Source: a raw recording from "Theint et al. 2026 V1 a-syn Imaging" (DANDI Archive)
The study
Thy1-jRGECO1a mice were injected in primary visual cortex (V1) with alpha-synuclein pre-formed fibrils, which seed aggregates, or a control solution, and imaged awake through a cranial window over the following months. The study asks how cortical alpha-synuclein pathology affects spontaneous and visually evoked activity.

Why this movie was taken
It is one of many recordings, not chosen for what it shows. Mouse 967, head-fixed, upper layers of V1, 3 months after injection; fibrils or control is not stated. Two-photon imaging of jRGECO1a, a red calcium indicator that brightens when neurons fire; aggregates are not reported. Left: fluorescence, fixed contrast. Right: dF/F over each pixel's 30th percentile, 0 to +83%, smoothed; its faint flickering grain is photon noise. By protocol, gratings in one of 8 directions were shown to the opposite eye for 1 s, with 3 s of gray between; onsets and directions are not in the file. The clip runs 0-59.6 s: 150 frames, each averaging 4 raw frames taken at 10 Hz (0.4 s per frame). Pixels 1.1 µm (unclear whether before or after resizing to 75%). Frames were rigidly aligned; motion in depth and bleaching were not corrected. The view may be rotated or mirrored.

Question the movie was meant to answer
Which cells or processes, if any, change in fluorescence during the gratings protocol, when, and how are these changes distributed across the field?

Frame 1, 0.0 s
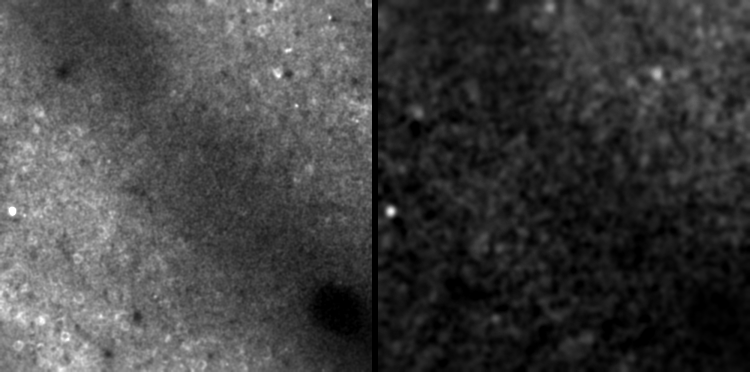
The tissue is upper-layer V1 in an awake mouse, where Thy1-driven jRGECO1a reports calcium, mainly in excitatory neurons. Somata appear as small rings because the indicator is largely kept out of the nucleus, and they sit in a hazy neuropil of unresolved dendrites and axons. The dark diagonal band is probably the shadow of a surface vessel absorbing light above the plane, and the round dark hole at its end is probably a vessel cut across; low signal there need not mean silent neurons.

When a neuron spikes, calcium enters through voltage-gated channels and binds the sensor, which brightens within tenths of a second. In Thy1-jRGECO1a mice the signal then halves in only about 0.11-0.18 s [PMC6181368], so a cell can go dark between two 0.4 s frames simply because it stopped spiking. In mouse V1, gratings normally recruit sparse, direction-tuned neurons along with broader neuropil input. The protocol asks whether that happens here, possibly against a background of fibril-seeded pathology.

At this moment the neuropil is already raised, about 20% above baseline across the band and about 7% on the near side. One compact body at the field's edge is roughly 70% above its own baseline, probably an active soma, and a weaker spot stands out across the band. Shared synaptic activity could raise the neuropil, but so could a depth shift or early bleaching. Nothing yet ties any of this to a grating.

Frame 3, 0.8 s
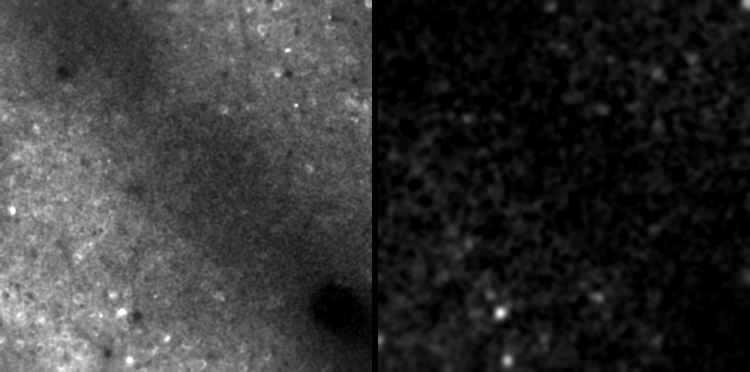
A small set of neurons probably fires around 0.4 s, while the neuropil brightens together to about 20% above baseline and falls back to about 4% by 0.8 s. Two somata beside a small vessel and two across the band rise well above baseline at 0.4 s. By 0.8 s one of the vessel-side pair remains bright, its neighbour has faded, and a cell below them is still strongly raised. These staggered changes fit separate calcium transients, with cells that fire longer staying bright, better than a uniform signal shift.

The neuropil rises on both sides of the band, and by nearly as large a fraction in its shadow. Shared synaptic input, visual or arousal-related, could produce this. Its loss within 0.4 s is well within the sensor's decay, and the same rings and vessel profiles stay in view, so a large depth shift is unlikely; the quick return also argues against early bleaching. The edge body halves its excess by 0.4 s and loses most of the rest by 0.8 s, as an active soma would when spiking stops. Nothing here identifies a grating onset.

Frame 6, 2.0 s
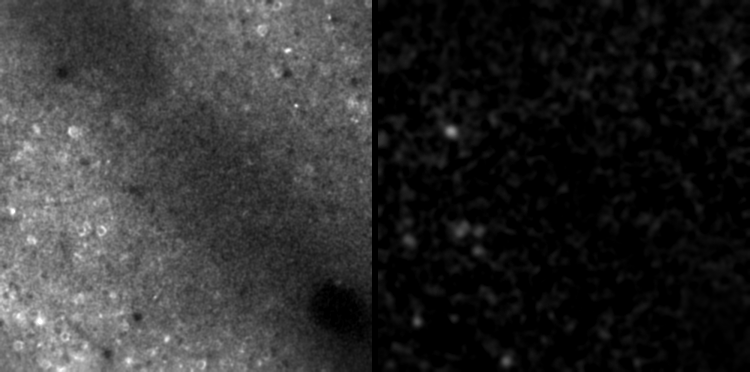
Activity passes from one small group of neurons to another, without recruiting the whole field. The strong vessel-side soma drops to near baseline by 1.2 s, no faster than the sensor allows once spiking stops. A soma at the near edge of the band starts to rise then and is clearest at 2.0 s, a build that fits repeated spiking. A different low-lying pair is raised at 1.6 s, and a loose cluster with ring-shaped somata is raised at 2.0 s. The neuropil stays within about 3% of baseline, so there is no sign of broad synaptic drive, as a field-wide grating response might bring.

Depth movement is a weaker rival. The pattern of rings and vessel profiles matches that of the first frames, so these exchanges are mostly cells brightening and fading within one plane, although a shift of a micron or two could still alter small processes. No onset can be assigned.

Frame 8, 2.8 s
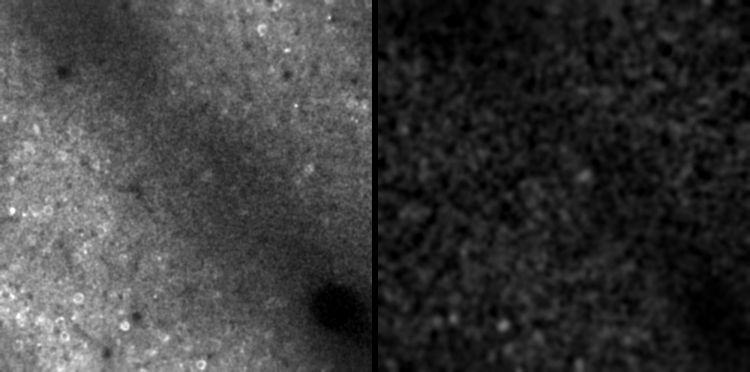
The neurons active at 2.0 s fall quiet together by 2.4 s, as the whole field dims to about 7% below baseline, and the neuropil then rebounds to about 9% above it by 2.8 s. The band-edge soma and the ring-shaped cluster lose nearly all their excess in one frame, which this fast sensor allows if their spiking stops. Rings, vessel profiles and neuropil dim in proportion and keep their pattern, so a large depth shift does not explain the drop. Reduced shared drive would lower the neuropil, but a small uniform focus or light change could also dim everything alike.

The rebound is similar on both sides of the band and, as a fraction, in its shadow. Shared synaptic or arousal-linked input would fit. Different somata now stand out: one ring low in the field, weaker neighbours, and a faint body within the band, probably a new set of sparsely firing cells. With only one earlier rise for comparison, the interval cannot be tested against a 4 s grating cycle.

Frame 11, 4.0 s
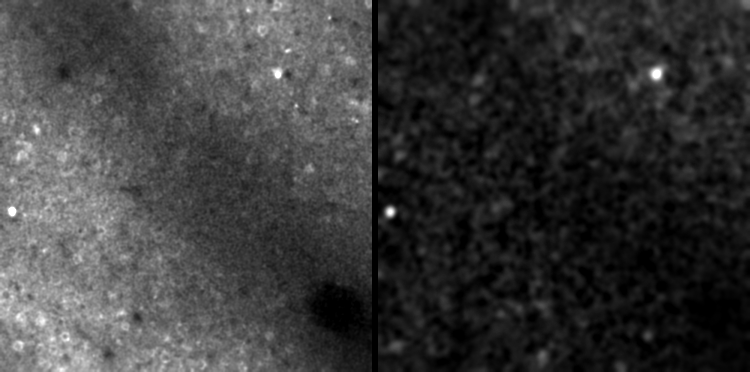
A neuron across the band, next to a small dark vessel profile, probably fires near the end of this interval. It is barely distinct at 2.8 s, faint at 3.6 s and strongly raised at 4.0 s, while a nearby ring-shaped soma and small bright processes stay in view. A rise this selective fits calcium entry during a spike burst better than a shift in plane.

The compact edge body, probably the one seen at the start, jumps by 3.6 s and stays high, more than 70% above its baseline. The rings around it keep the same overall arrangement, so spiking is the better explanation here too. A smaller spot near it lasts only one frame.

The neuropil reaches its peak at 3.2 s, about 17% above baseline, alongside a brief low-lying group of somata. It then declines without returning to baseline: at 4.0 s it is still about 14% up across the band but only about 6% on the near side. The strongest single-cell signals therefore follow the peak, on a lingering neuropil rise that is stronger across the band. Shared synaptic input could link them, but no grating onset can be assigned.

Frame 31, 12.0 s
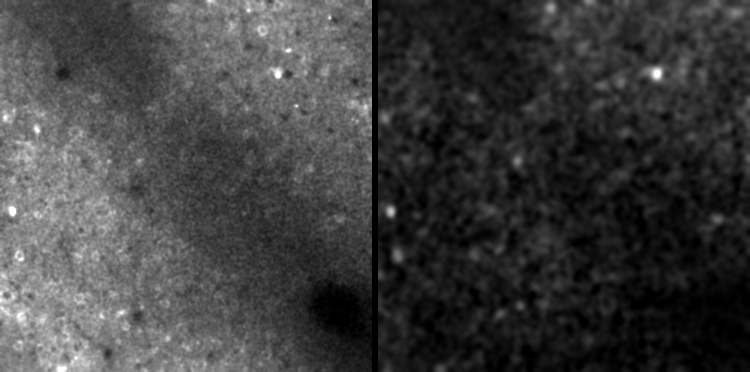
The neuropil rises twice more, joined each time by the same two bodies, which suggests input recurring near the 4 s trial period. It reaches about 20% above baseline at 7.6 s and 16% at 11.6 s, both times more strongly across the band (about 25%) than on the near side (12-17%). The body beside the vessel profile and the compact edge body, far apart, brighten with both rises and are dim at 8.8 s, when the field is about 8% below baseline. Rings and vessel profiles keep their pattern and relative contrast through that drop, so a large change of depth does not explain it. Calcium transients in two driven neurons, on shared synaptic input, fit better than structures moving in and out of focus.

A low-lying corner soma also fires between the rises: it is strong at 4.8-5.2, 6.4, 7.6-8.4 and 9.6 s, staying bright at 8.4 s while its surroundings darken. Another low-lying soma brightens at 9.6 s and is weak by 10.0 s.

Grating-driven input would recur in this way, but so would arousal or small movements triggered by trials. Without recorded onsets they cannot be separated.

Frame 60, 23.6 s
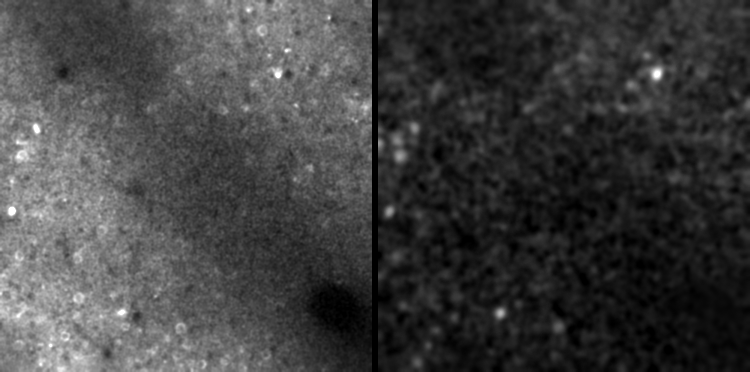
The neuropil keeps rising near every fourth second, weakly at 16.0 s (about 8% above baseline), strongly at 19.6 s (19%) and moderately at 23.6 s (11%). This strengthens the case for a trial-linked process. Between rises the field returns to about baseline, as at 21.6-22.0 s, or dips 6-8% below it, as at 12.8 and 16.4 s, while the same rings and vessel profiles stay in view. A large depth change is therefore not behind the swings.

The body beside the vessel profile joins all three, weakly from 15.2 to 16.0 s and strongly at 19.6 and 23.6 s, the last time already bright at 22.4 s before the neuropil peaks. The edge body responds at 19.6 s and by 23.6 s but not near 16 s, so the two probably receive different drive on each trial.

A low-lying body beside a small vessel is a strong firing candidate. It jumps at 20.4 s with a row of fainter neighbours, stays high at 20.8 s and declines by 22.0 s; since the sensor halves in under 0.2 s, so slow a decline suggests spiking that tapers off. Its weaker return at 23.6 s is probably renewed spiking. A ring-shaped group near the edge body has also brightened by then, with no field-wide recruitment of somata.

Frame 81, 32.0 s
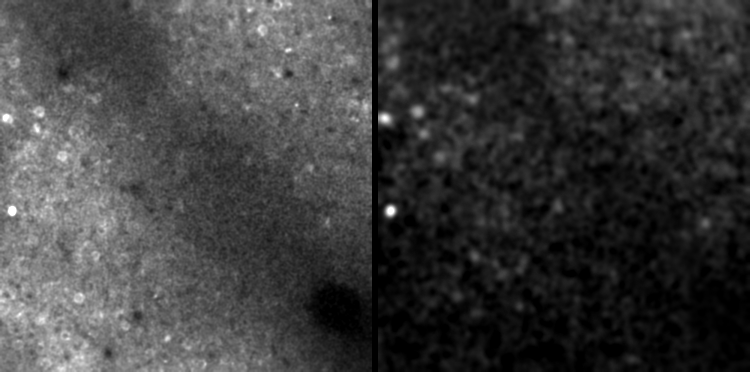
The tissue shifts to a different depth from about 26.8 to 29.2 s and settles back over the next second. Many rings low on the near side fade, while another set of somata comes into view, including a cluster across the band and bright cells near the edge. Body movement could displace the cortex in this way; in behaving mice, axial shifts of several microns can accompany locomotion [PMC7318612].

The neuropil beat continues through the displacement, with rises of about 18% at 27.6 s and 15% at 31.6 s, 4.0 s apart. The edge body is bright with both. The body beside the vessel profile is bright at 24.0 and 27.6 s but barely exceeds its surroundings at 31.6 s. An extra rise of about 18% at 29.6 s coincides with the plane returning, so movement or an arousal change linked to it may contribute.

The near-edge soma is a firing candidate: it dips at 28.4 s, then becomes strongest at 28.8 s while the displaced plane is steady and the field darkens. The low-lying body beside the small vessel is less certain, since it may also be better centred at this depth. A second compact edge body, bright at 24.8-26.4 s, returns at 29.6-30.8 s. A soma nearby stays high from 30.0 to 31.2 s and falls by 31.6 s, fast enough to be spiking that stops.

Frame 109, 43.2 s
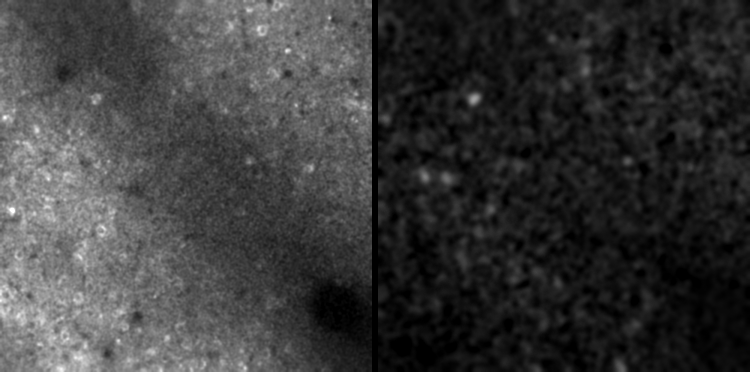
The tissue stays in one plane while the trial-period beat continues, and individual neurons join different beats. The neuropil rises weakly at 35.6 s (about 6% above baseline), clearly at 39.6 s (14%) and again at 43.2 s (8%), each time more across the band than on the near side. The edge body is strongly raised from 35.6 to 36.4 s and from 39.6 to 40.0 s. The body beside the vessel profile no longer stands out above the neuropil.

At 39.6 s a soma beside the small vessel near the band jumps by more than 80%, weakens by 40.0 s and is gone soon after. A brief transient confined to this one beat is what a direction-tuned neuron would give, but a spontaneous burst is possible.

From 40.4 to 42.4 s the field dims, at most to about 8% below baseline. Rings and vessel profiles keep their pattern and relative contrast, so a large depth shift is not responsible. During the dimming one low-lying body is raised at 40.4-40.8 s and a different one just below it at 41.2-41.6 s, probably two neurons firing in turn. At 42.8 s the signal recovers low in the field first, and by 43.2 s it is stronger across the band. A band-edge soma and a pair of cells then stand out, with few other somata recruited.

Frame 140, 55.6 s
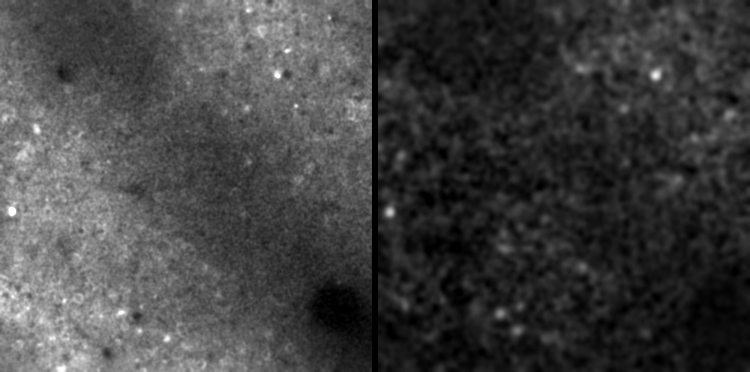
The neuropil continues to rise about every 4 s, weakly at 47.6 s (about 7% above baseline), strongly at 51.6 s (17%) and again at 55.6 s (12%), strongest across the band. The edge body follows each rise. The body beside the vessel profile, inconspicuous in the preceding trials, is modestly raised at 51.6 s and strongly at 55.2-55.6 s, leading the neuropil the second time. Its response has therefore recovered.

The soma beside the small vessel near the band fires strongly at 51.6 s, 12.0 s after its burst at 39.6 s, and stays quiet in the two intervening beats. Firing in selected trials at the common phase fits a direction-tuned neuron, although two bursts cannot prove tuning.

From 52.4 to 54.8 s the field is below baseline, by 9-10% at first. Rings and vessel profiles keep the same pattern and relative contrast, so this is a dimming of the whole field in place. Lower activity, a small uniform change of focus or altered light collection could produce it. A low-lying ring raised at 53.6-54.0 s is probably firing. At 55.6 s the set of visible cells begins to change slightly, as if the tissue has started to move.

The beat's regularity makes a trial-linked cause likely: visual input, arousal, or movement triggered by the trial.

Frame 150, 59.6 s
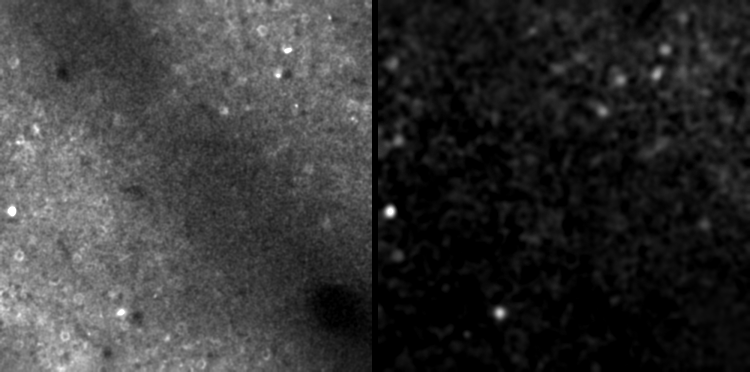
The tissue sits at a different depth from about 56.0 s, partly returning toward the end, while neurons still fire on top of that displacement. Several low near-side rings weaken and other somata appear, including the compact body just above the vessel-side body, which stays bright throughout. It is weakest near 57.2-57.6 s, so its own activity or further small movements also change it.

The neuropil falls from about 12% above baseline at 55.6 s to about 1% at 56.4 s. A rise to about 8% at 57.6 s comes midway through the 4 s cycle and is more even across the field than the regular rises, so movement or arousal may produce it. The field then dips about 4% at 58.4-58.8 s.

A low-lying ring is a firing candidate: it is bright at 57.2-57.6 s, remains raised through the drop to 58.8 s and is gone by 59.6 s. Two band-edge somata at 57.6 s are less secure because the plane has moved.

At 59.6 s, 4.0 s after the last regular rise, the edge body and the vessel-side body are bright again. The neuropil is up about 11% across the band but near baseline on the near side, as expected if the next beat is beginning. The clip ends with a beat that persists despite displacement, but no onset record to tie it to a grating.

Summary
In awake V1, jRGECO1a brightens when spikes bring calcium into neurons; in Thy1-jRGECO1a lines it then halves in about 0.11-0.18 s [PMC6181368]. Here the neuropil, two prominent bodies and some sparse somata brightened on a regular beat. Neuropil rose by 4-20% near 0.4, 3.2, 7.6, 11.6, 16.0, 19.6, 23.6, 27.6, 31.6, 35.6, 39.6, 43.2, 47.6, 51.6, 55.6 and, at the end, 59.6 s, more strongly across the band than low on the near side. Most swings happened in an unchanged plane: rings and vessel profiles kept their pattern in bright and dark frames alike, including the dips of 8-10% near 8.8, 42.4 and 52.4-53.2 s. Clear changes of depth occurred only at about 26.8-29.2 s and from 56.0 s, when part of the set of visible somata changed. Neurons probably fired off the beat too, including a corner soma at 4.8-9.6 s and a low-lying body at 20.4-21.6 s.

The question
Partly answered. A 4.0 s cycle accounts for 43% of the variance in field brightness, against about 6% expected by chance. Two other mice viewing gratings show the cycle (27-30%) and a third only weakly (15%), while two black-screen recordings of this mouse, 2-3 months later, do not (4-6%). A trial-linked process is therefore very likely. The edge body joins nearly every beat. The body beside the vessel profile joins through 27.6 s, weakly near 16 s, and again from 51.6 s. Other somata join few beats: one beside a small vessel near the band fired strongly only at 39.6 and 51.6 s. Visual drive to the neuropil is the likeliest cause, since gratings evoke reliable neuropil responses in mouse V1 [PMC5519560], but trial-linked arousal or small movements are not excluded. Without onsets or directions, no tuning or fibril effect can be established.

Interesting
1. The body beside the vessel profile is weak or absent from about 31.6 to 47.6 s, although neuropil around it still pulses and no lasting change of plane was found. Its input or excitability may have changed; a very small drift remains possible. Confidence in the dissociation is high, in its cause low. Trial times and a depth stack would test this.

2. The beat is graded, about 13-16% above the between-beat level at one end of the field and 2-6% at the other. The dark vessel hole hardly brightens, so screen light leaking into the detector is unlikely. The gradient could reflect retinotopy or tilt of the imaging plane. Confidence in the gradient is good, in its origin low. Retinotopic mapping would separate these.

3. A ring low in the field often rises about 2 s after the beat, near 5.6, 9.6, 13.6, 22.8, 49.2, 53.6 and 57.6 s. It could respond after the grating ends, or be suppressed during it. Confidence is moderate, since it was one of many cells examined. Stimulus-aligned averages over more trials would test this.

4. In averaged frames the vessel-side body is a small ring with a bright cap, and the edge body swells from a bright wedge to a full oval. Both change by more than 80%, which argues against simple autofluorescence. Indicator also accumulates in lysosomes in these lines [PMC6181368] and could add to steady brightness. Identity needs a depth stack and histology, including any link to pathology.

